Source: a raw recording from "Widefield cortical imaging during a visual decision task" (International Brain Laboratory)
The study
Live widefield calcium imaging of the dorsal cortex in head-fixed mice that turn a wheel to report which side a visual grating is on. The collection holds excerpts from several mice and sessions.

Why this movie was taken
It is one routine session excerpt, not chosen for what it shows, and may be uneventful. Left panel: fluorescence under 470 nm light. Right panel: change from the excerpt's own mean (mid-grey none, white +6%, black -6%). There are 417 frames from 0 to 40.0 s, about 0.1 s apart, with one contrast for the whole movie. Grating onset, side and contrast, then reward: 3.1 s left 100%, 3.5 s; 8.0 s right 100%, 8.2 s; 11.4 s left 100%, 11.6 s; 17.3 s left 100%, 17.6 s; 20.4 s left 6.25%, 20.8 s; 23.5 s left 100%, 23.8 s; 26.4 s right 100%, 26.6 s; 30.9 s right 6.25%, 31.2 s; 34.0 s right 25%, 34.2 s; 37.2 s right 25%, 37.5 s. The signal is not corrected for blood flow, so changes may mix calcium and blood. Wheel movement is not given. Scale, orientation and mouse line (hence the indicator) are not recorded.

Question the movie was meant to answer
Does fluorescence across the dorsal cortex change during the task, where and when, and is any change related to grating onset, side, contrast or reward?

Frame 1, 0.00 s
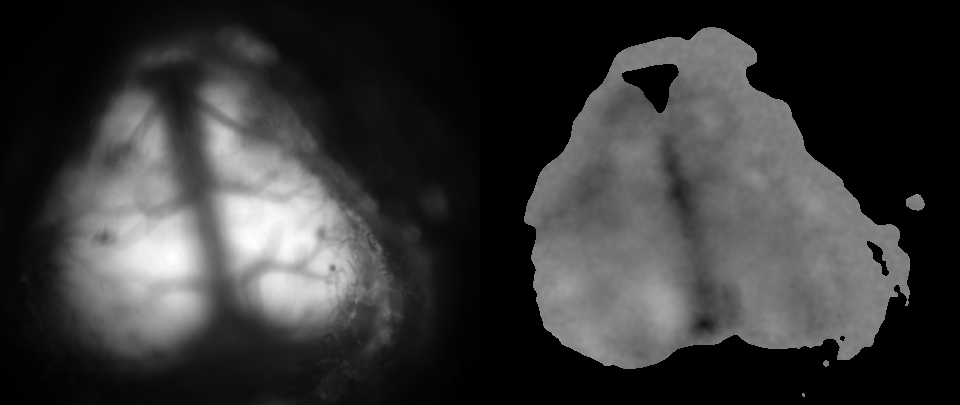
The dorsal cortex of an awake mouse is being viewed through the skull or a window, with both hemispheres flanking the superior sagittal sinus and surface veins draining into it. The narrow end is probably frontal and the broad end posterior, judging by outline and vessels, which would put visual areas in the broad part, somatosensory cortex further forward and laterally, and motor cortex toward the narrow end. The indicator, presumably expressed in cortical neurons, brightens as spiking and synaptic input raise calcium, so each patch reports a summed population. Haemoglobin in the vessels absorbs the light, making them dark, and blood volume changes will add slower signals.

The task should engage visual cortex opposite the grating, then, in other work, motor and frontal areas as the mouse turns the wheel and takes reward.

The first listed grating is 3 s away, so this is activity without a listed stimulus. Most cortex sits near its excerpt mean, with a weakly raised posterior medial patch in one hemisphere and a slightly lowered lateral patch further forward in it. The strongest decrease follows the sinus, where few neurons lie, so it more likely reflects blood or slight brain movement than neuronal silence.

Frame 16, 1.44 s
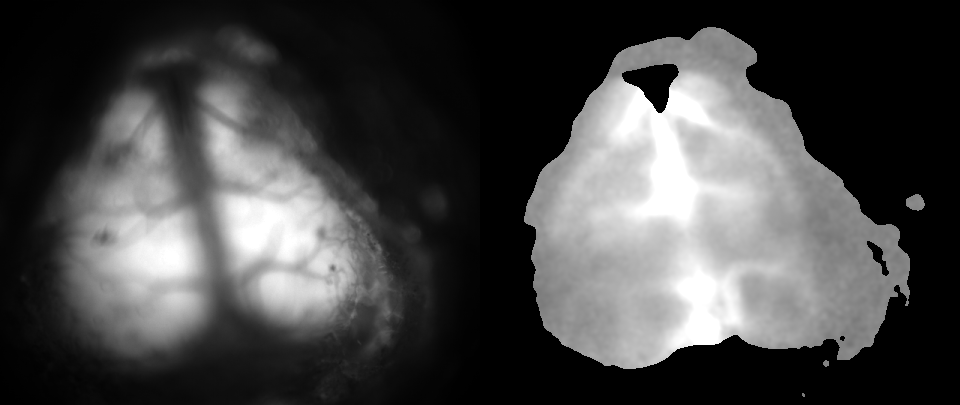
The dorsal vessels and the tissue beside them swing from strong dimming to strong brightening with no listed grating, so this is spontaneous or linked to unrecorded behaviour. Over the first 0.8 s the sinus and its tributaries dim, probably from more absorbing blood. Matching anterolateral patches in both hemispheres, probably sensorimotor cortex, dim too and partly recover by 1.15 s; that could be falling neuronal calcium, rising blood volume or both.

Between 1.15 and 1.44 s the sinus, its frontal branches and the posterior veins flip to bright, while the lateral margins stay near their mean, which argues against a lamp change. This is faster than usual neurovascular coupling, whose flow responses take about a second. The vessels brighten without paired bright and dark edges, so abrupt venous emptying or a depth shift fits better than sideways motion. In other work, body movement changes intracranial pressure and displaces the brain. The weaker frontal and medial brightening may include calcium, but this channel cannot separate it.

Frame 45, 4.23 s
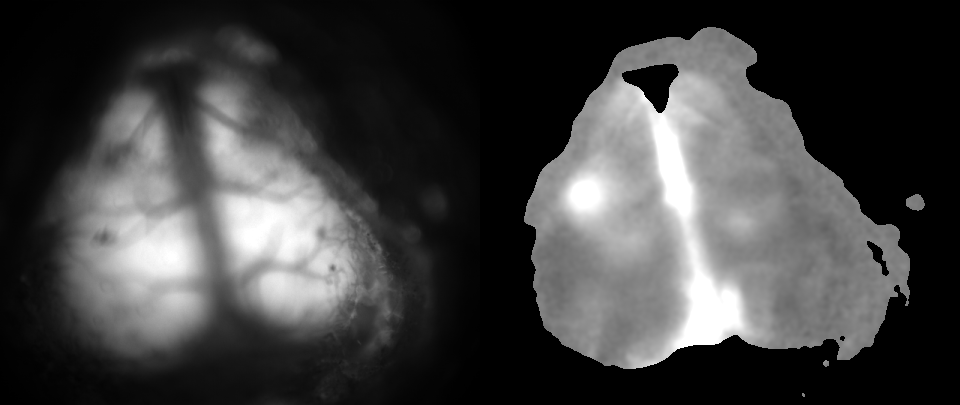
Posterolateral cortex, probably visual, answers the first grating while a lateral sensorimotor patch runs its own course in the other hemisphere. At 3.37 s, 0.27 s after the left 100% grating, a focal spot lights up, and it sharpens by 3.46 s; the region is about 3.5% above its mean at 3.56 s, while the matching cortex opposite stays below its mean. The spot forms while the sinus is still below its mean and before the 3.5 s reward, so neither vessel brightening nor reward can explain its start. In other mice turning a wheel to gratings, visual cortex opposite the stimulus responds first and widespread bilateral activity follows (PMC8324299).

The lateral patch, probably somatosensory, grows from 1.35 s, peaks near 1.8 s, fades by 2.40 s, lies in a dimmed area until 3.37 s, then returns by 3.75 s and is compact and strong at 4.23 s. Its shape, away from the large veins, favours neuronal calcium. The other side brightens less and more diffusely, as a one-sided forepaw or face drive might produce. Its pre-grating episode shows that the trial is not required.

The sinus darkens from about 2.2 s, then flips bright at 3.56 s, just after reward. This repeats the earlier untriggered swing, which suggests a movement-linked blood or depth change.

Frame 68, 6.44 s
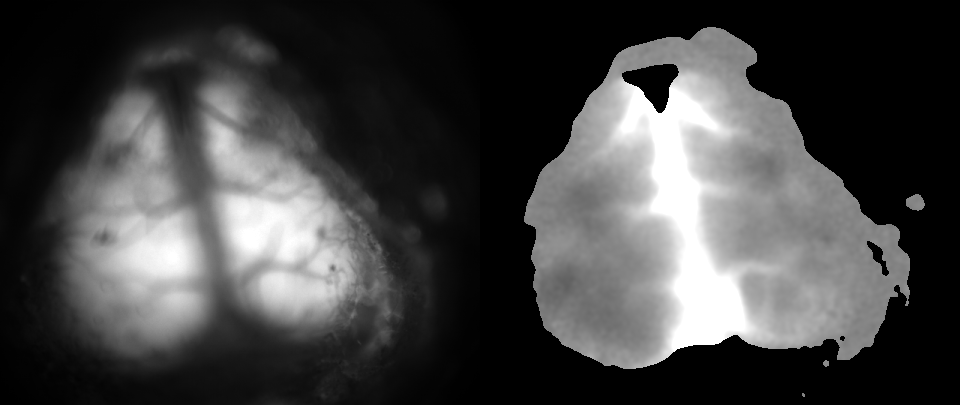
The lateral, probably somatosensory patch switches off and then drops below its mean. It is weaker at 4.62 s, gone by 5.00 s and among the most dimmed tissue outside the vessels by 5.67-6.06 s. Blood arriving about 1.5 s after local activity would absorb light at this very site. However, anterolateral cortex in the other hemisphere also dims by 6.06 s without comparable prior activation, so a shared fall in calcium, perhaps during quiet rest, is as likely. Recovery of both areas by 6.44 s is quick for blood clearance alone, favouring returning calcium or a movement-linked optical change.

The sinus darkens for about a second from 5.00 s, then flips bright within 0.4 s along with its frontal and transverse tributaries. This slow-dark, fast-bright cycle now recurs almost 3 s after reward and before the next grating, so it is not simply task-locked. Veins probably fill during stillness and are squeezed or displaced when the mouse moves.

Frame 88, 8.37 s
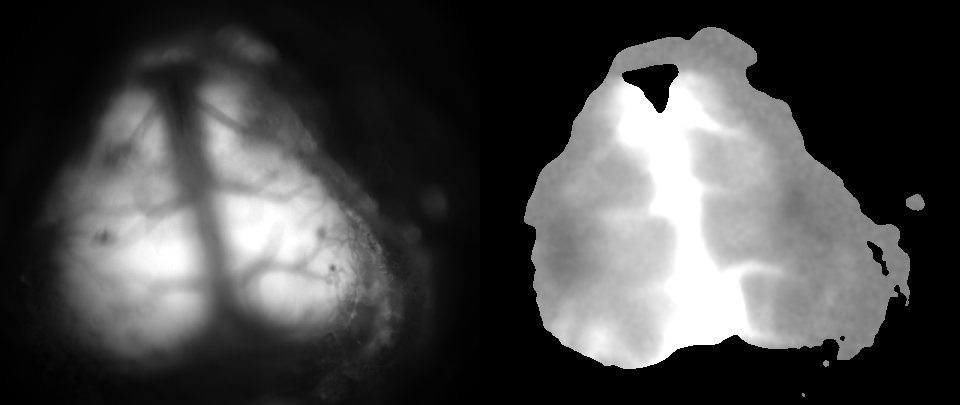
Cortex goes from a brief lateral burst into probable quiescence, then visual cortex and the rest re-engage with the trial. The lateral, probably somatosensory patch peaks at 6.73 s, well before the grating, fades by 7.12 s and is nearly gone by 7.40 s, so touch or movement is likelier than vision. The sinus darkens over the same period. A weaker posterior brightening in the other hemisphere near 6.7-7.0 s shows that this region also fluctuates without a listed grating.

Anterolateral cortex then dims in both hemispheres, most deeply at 8.08 s. Blood called in by the burst could contribute on its side, but the matching dimming opposite and recovery by 8.37 s favour falling sensorimotor calcium. In this task a grating appears only after the wheel has been held still for 400-700 ms (PMC8137147), which fits.

Posterior, probably visual, cortex lights up at 8.17 s, about 0.17 s after the right 100% grating, in the hemisphere that had the burst. It rises from 0.7 to about 4% above its mean in 0.2 s, while the matching cortex opposite falls slightly. This mirrors the left-grating response at 3.46 s, as contralateral vision should. The small spots stand out at 8.17 s, before the sinus and tributaries flip bright at 8.27 s, so vessel brightening alone does not explain them.

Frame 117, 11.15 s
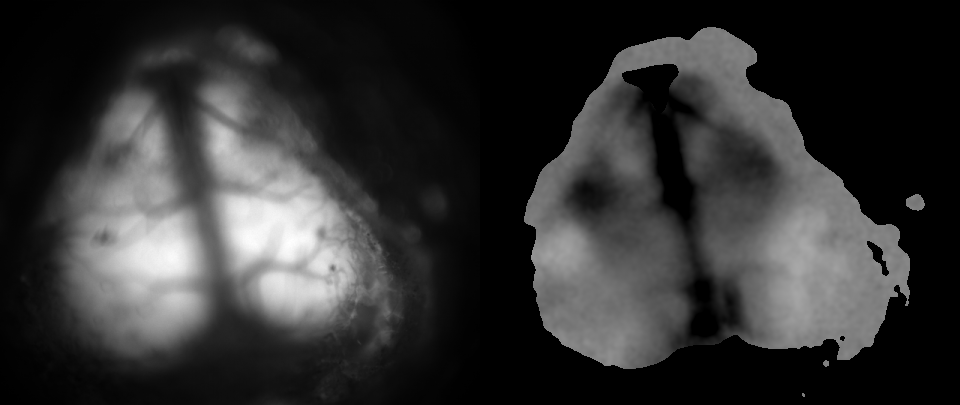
Sensorimotor cortex fires two paired bursts after the trial, then falls silent or fills with blood before the next one. By 8.85 s, about 0.65 s after reward, compact anterolateral patches are bright in both hemispheres. Their symmetry and compactness favour neuronal calcium, perhaps from licking or using both forepaws. They fade by 9.33 s, then brighten again at 9.62 s, 1.4 s after reward, as broader patches on both sides. The second burst is lopsided: one side reaches 5% and is still bright at 9.81 s, while the other reaches 3.6% and has almost gone. The sinus is back near its mean by then, which favours calcium over a shared optical change. In this task the grating stays on screen for 1 s after a correct choice (PMC8137147), so the burst also follows the end of the trial.

The same sites are deeply dimmed at 10.67-11.15 s while the sinus darkens progressively from 9.81 s. Blood following the bursts could contribute, but the 8.08 s trough came without a matching paired burst, so quiet holding before the 11.4 s grating also fits. Lateral cortex just behind brightens on both sides by 11.15 s, possibly from whisking.

The posterior response of 8.17 s weakens by 8.85 s, and the same region brightens again with the second burst at 9.62 s, so it is not driven by grating onset alone.

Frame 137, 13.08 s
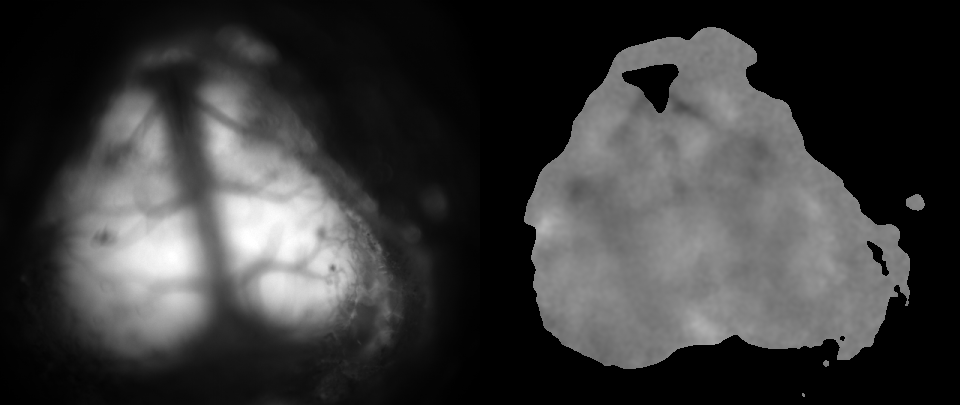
Sensorimotor cortex leaves its pre-trial trough as the trial begins, while posterolateral, probably visual, cortex answers the left grating. The anterolateral areas are still dimmed at 11.44 s, just after the left 100% grating appears, but both are bright by 11.83 s and peak near 11.9-12.0 s at 5-6%, one as a compact patch and its partner more diffuse. So fast a reversal favours returning calcium, probably from wheel turning or licking, over blood clearance alone, although the sinus and tributaries flip bright at 11.63 s. The patches are gone by 12.40 s while the sinus is still bright.

In the hemisphere opposite the compact patch, the posterolateral spot that followed the earlier left grating returns. It is sharp at 11.54 s, about 0.14 s after onset and before the vessels flip, and its region reaches 3.8% above the mean by 11.83 s, against 0.9% at the matching site opposite. The region was already diffusely raised at 11.35 s, so arousal or anticipation supplies part of the signal and vision adds the focal, one-sided part. The spot fades by 12.79 s.

The sinus stays bright for about 1.4 s, past the end of the patches, then collapses to its mean within 0.1 s at 13.08 s, too abruptly for slow refilling alone. By then nearly all cortex sits near its mean.

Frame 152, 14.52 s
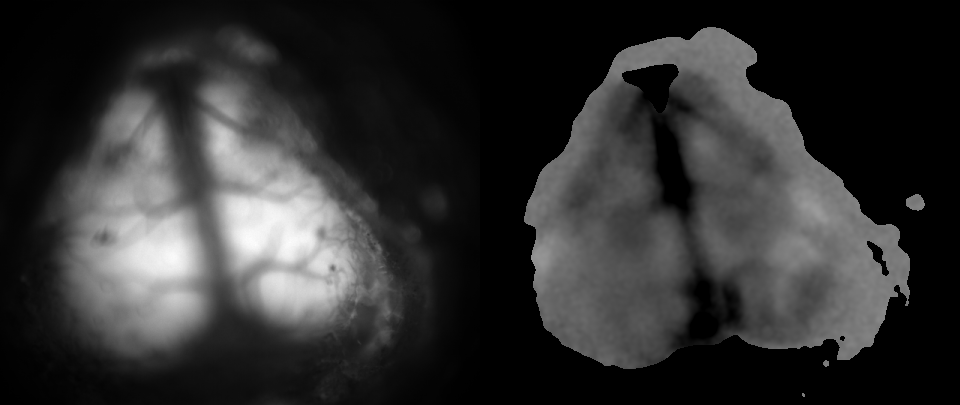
Sensorimotor cortex fires another strong paired burst, about 1.9 s after the last reward, as it did 1.4 s after the previous one. Anterolateral patches brighten in both hemispheres by 13.27 s, one of them before the sinus does, and peak at 13.46 s at 5-6%, as large as the earlier trial bursts, while the anterior sinus and its frontal branches turn bright. By 13.65 s the sinus is back near its mean, yet the patches persist, so neuronal calcium is their likeliest source. A bout of limb or face movement probably drives both.

The stronger patch becomes a curved band extending backward, perhaps as neighbouring body areas join in, while its partner shrinks to a spot; both are gone by 14.52 s. The sinus loses its brightness within 0.1-0.2 s, which favours a pressure or depth change over slow refilling.

Posterior, probably visual, cortex dims from 13.56 s, first and more deeply opposite the stronger patch and then on both sides, reaching about 3% below its mean near 14.3 s through falling calcium or arriving blood. By 14.23 s much of the medial cortex dims too.

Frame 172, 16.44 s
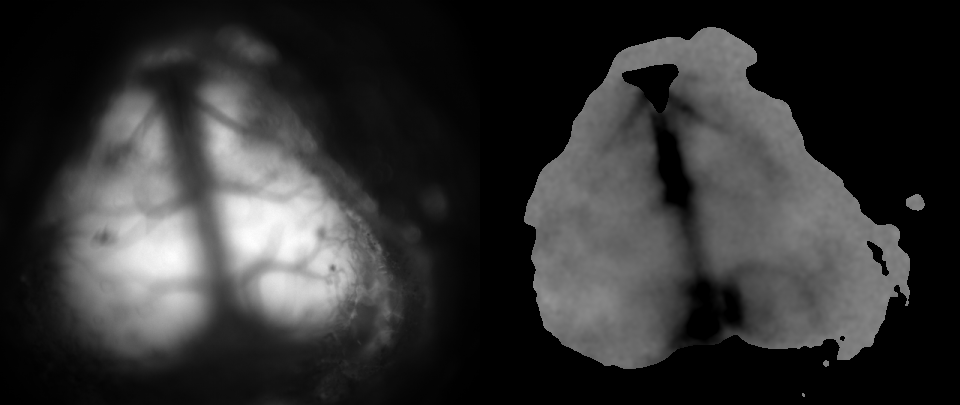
Sensorimotor cortex sits in another trough while smaller, probably whisker-related circuits fire, and a brief movement-like event then interrupts it, all without a listed grating or reward. From 14.81 s the anterolateral areas dim in both hemispheres, roughly 1.3 s after their paired burst peaked, so arriving blood is plausible, as is quiet withdrawal of calcium.

Lateral cortex behind the trough brightens first in one hemisphere, peaking near 15.10 s. In the other, a lateral spot and a medial frontal spot on either side of the dimmed area emerge by 15.19 s, are clear at 15.29-15.48 s and fade together by 15.77 s. In other work, stimulating a whisker recruits whisker somatosensory cortex and then whisker motor cortex (PMC8285666). Their compactness and shared timing, while the sinus stays dark, favour neuronal calcium.

At 15.96 s the sinus and tributaries flip bright for a single frame, and the anterolateral areas leave their trough and rise to 3-4% above their mean by 16.06 s. The vessels are dark again by 16.25 s, so this is the shortest swing so far, probably a brief movement. The anterolateral brightening outlasts it by 0.2-0.3 s, favouring some calcium, and ends by 16.44 s. Posterolateral, probably visual, cortex in the hemisphere with the paired spots dims by 16.15 s.

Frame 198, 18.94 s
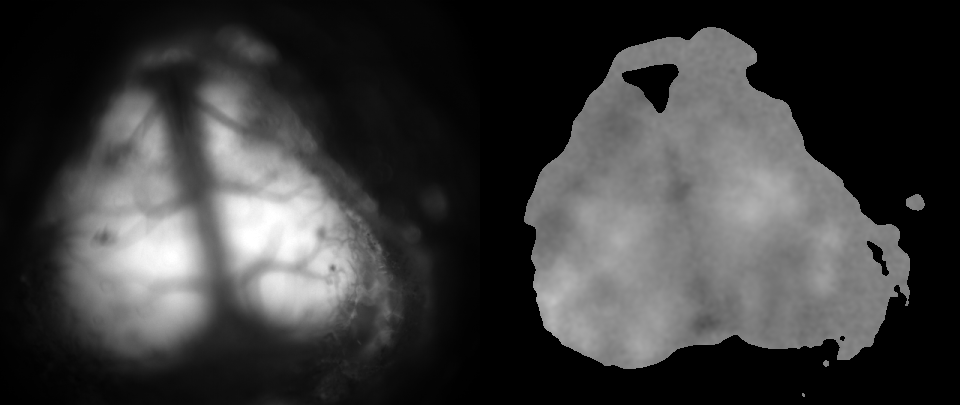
Sensorimotor cortex falls back into its pre-trial trough and then re-engages through the trial, with a visual response on one side. Anterolateral areas dim again in both hemispheres by 16.83 s and stay low at 17.31 s, as the left 100% grating appears. More than 3 s have passed since their last paired burst, so blood called in by it is an unlikely cause; quiet holding before the grating fits better, although the darkened sinus leaves a shared blood or depth change possible.

By 17.60 s, 0.3 s after onset, a posterolateral, probably visual, spot stands out in the hemisphere that answered the previous left gratings. Its region rises from its mean to 2.5%, against 0.6% opposite. The sinus flips in the same frame, but the tributary beside the spot is not yet bright, so the spot is not simply that vein. This is a third left 100% grating with the same focal response.

Medial patches, probably limb or trunk somatosensory cortex, rise on both sides, sharper in one hemisphere, then paired anterolateral patches peak near 17.98 s. By 18.56 s the sinus is slightly below its mean, yet medial patches remain on both sides, favouring neuronal calcium from wheel turning or licking. A second, 0.2 s sinus flash at 18.75 s comes with a weak rise in the same areas, 1.15 s after reward. By 18.94 s activity is diffuse.

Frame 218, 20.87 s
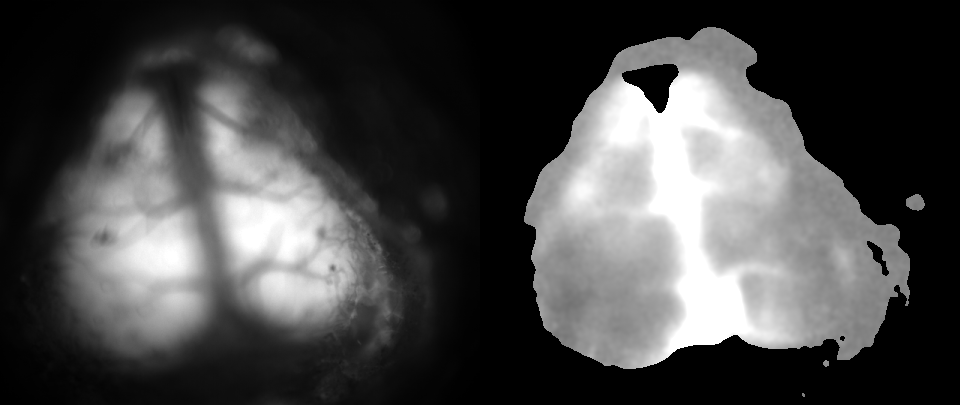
Sensorimotor cortex returns to its pre-trial trough, then leaves it as the low-contrast trial unfolds. The sinus darkens by 19.23 s, and matching anterolateral areas dim and stay low through 20.48 s, as the left 6.25% grating appears. Falling calcium during quiet holding fits again, but blood called in by the 17.98 s burst could contribute.

By 20.58 s, about 0.2 s after onset, a small frontal patch, possibly motor cortex starting the wheel turn, brightens in one hemisphere while the sinus is only part way back to its mean. Posterolateral, probably visual, cortex opposite is raised by 2-3%, but it had climbed from 20.19 s, before the grating, and gains little afterwards, with no new focus where the full-contrast left gratings gave one. The faint grating therefore gives no clear visual response.

At 20.67 s the sinus and tributaries flip bright, about 0.3 s after the grating and 0.13 s before the listed reward, so reward cannot trigger it; movement or the onset cue can. Anterolateral cortex climbs out of its trough in the same frames and one lateral site is nearly 5% above its mean by 20.87 s, although the optical change clouds its size.

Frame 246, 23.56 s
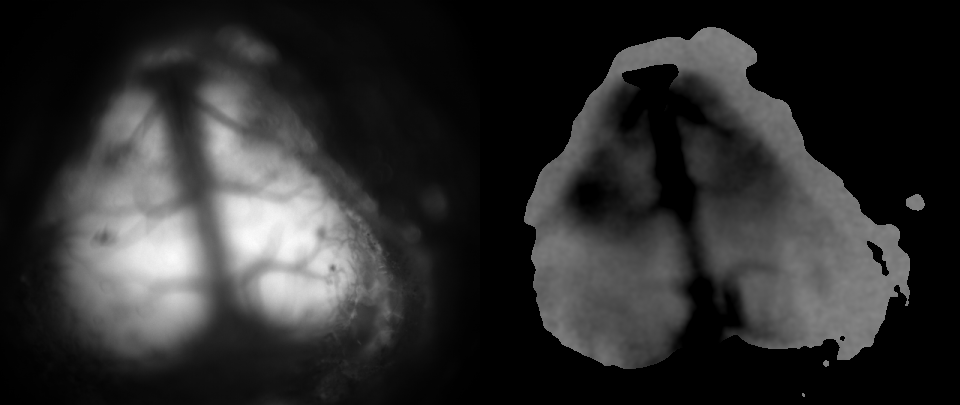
Sensorimotor cortex fires two separate bursts after the low-contrast trial, then sinks back into its pre-trial trough. The lateral spot I was unsure of at 20.87 s has become a clear anterolateral patch in one hemisphere by 21.35 s, with weaker activity opposite. It is gone by 21.73 s although the sinus is still bright. Paired patches then appear at 22.21 s, about 1.4 s after reward, when the sinus is at or below its mean. This mismatch in both directions favours neuronal calcium, perhaps from successive licking or forelimb bouts, over a shared optical change.

The patches vanish by 22.69 s. Dimming starts in one hemisphere by 23.08 s and deepens on both sides by 23.56 s, as the sinus and frontal tributaries darken. It covers the burst sites about 1.3 s after the burst, so arriving blood is plausible alongside quiet holding. The left 100% grating is only about 0.06 s old, too recent to explain the trough or expect a visual response.

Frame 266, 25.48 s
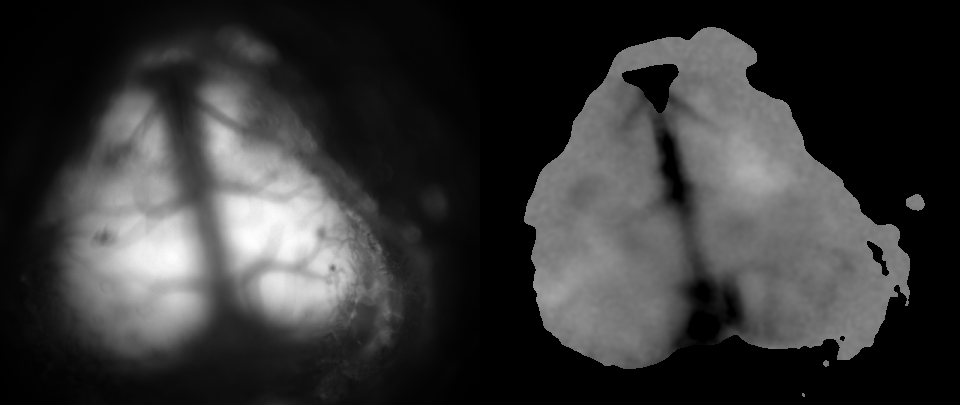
Sensorimotor cortex leaves its pre-trial trough within 0.3 s in a paired burst, then fires again on one side. The trough is gone by 23.85 s, just after reward, too fast for blood clearance alone, although the sinus and tributaries flip bright from 23.75 s and cloud the reading. Both anterolateral areas reach about 4% near 24.0 s; one fades first, so by 24.23 s the patch stands out in only one hemisphere, probably through wheel turning or licking. It weakens by 24.52 s, while the sinus stays bright.

After near-uniform calm at 24.81 s, the same site brightens more compactly at 25.10-25.19 s as the sinus darkens, which favours neuronal calcium. This is about 1.3 s after reward, like the 9.62, 13.46 and 22.1 s bursts at 1.3-1.9 s, so some bursts may reflect later licking, grooming or the end of the trial.

Probable visual cortex answers this left 100% grating only weakly. Small posterolateral foci emerge at 23.75 s, 0.25 s after onset, in the hemisphere that answered earlier left gratings, and that region rises about 2.6% to above its mean by 23.94 s. The matching region opposite rises almost as much from a deeper dip, so the side difference is small.

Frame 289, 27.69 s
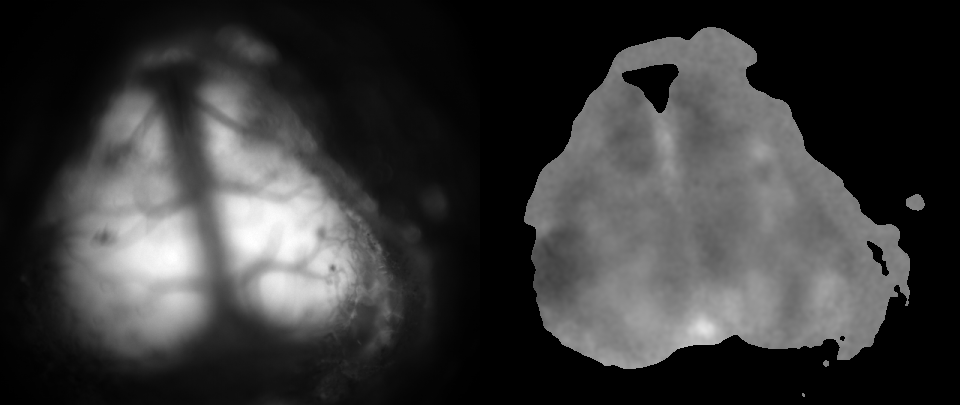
Sensorimotor cortex sinks into its pre-trial trough again, then leaves it in the largest one-sided surge so far. From 25.87 s the anterolateral areas dim in both hemispheres and are deepest near 26.25 s, before the right 100% grating. The 25.10 s burst was one-sided, yet dimming appears first and more clearly opposite it, so blood called in by that burst is a poor full explanation. Quiet holding fits better, although the sinus darkens too.

By 26.83-26.92 s, about 0.3 s after reward, anterolateral, medial and frontal cortex brighten massively in the hemisphere opposite that burst, while the sinus and tributaries, which flipped at 26.73 s, are bright. The lopsidedness suggests one-sided calcium from wheel turning or licking on top of a movement-linked optical change; a weaker patch persists at 27.31 s.

Posterior, probably visual, cortex joins in on the same side, the one that answered the earlier right 100% grating. A focus there is faint at onset, stands out at 26.63 s, 0.23 s after it, and its region climbs from 1.4% below its mean to 4% above by 26.83 s, more than the matching region opposite. Vision probably contributes, though the surge soon covers it. A separate lateral spot behind the trough was present before the grating, so whisking or anticipation is likelier there; it is dimmed by 27.31-27.69 s.

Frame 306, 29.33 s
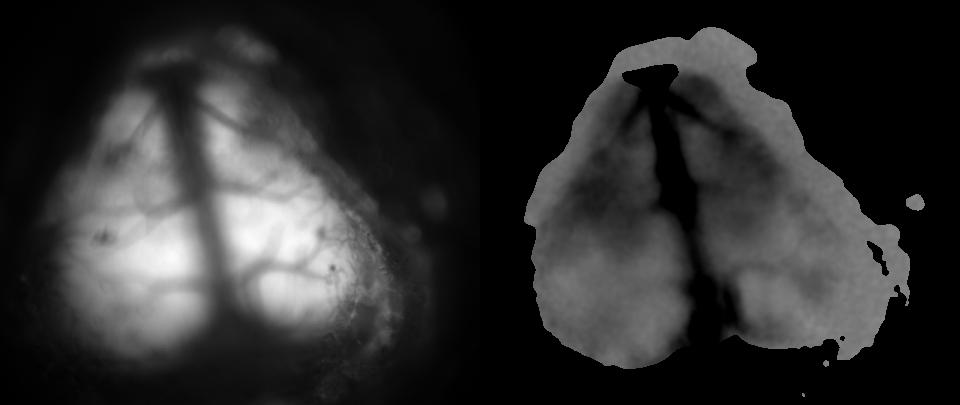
Sensorimotor cortex passes from a one-sided, probably whisker-related burst into its next trough, with no listed grating until 30.9 s. In the hemisphere opposite the 26.92 s surge, cortex is mildly raised by 27.98 s, then a medial frontal patch and a lateral spot stand out by 28.17-28.27 s. The lateral spot persists to 28.75 s, when the frontal patch is already weaker. The sinus rises slightly at 28.27 s but never reaches its mean and then darkens while the lateral spot stays about 2.5% above its own, so neuronal calcium is the likeliest source. The pairing resembles the 15.3-15.5 s event and supports linked whisker somatosensory and motor activity, although whisking is not recorded. It also comes 1.6 s after reward, so post-reward behaviour could be the trigger.

Anterolateral dimming appears at 28.46 s on the surge side, about 1.5 s after the surge, so arriving blood is plausible there. It eases at 28.75 s, then deepens on both sides by 29.33 s, which blood from a one-sided surge explains poorly. Quiet holding before the next trial fits better, but the dark sinus and frontal tributaries suggest that venous filling or a depth change contributes.

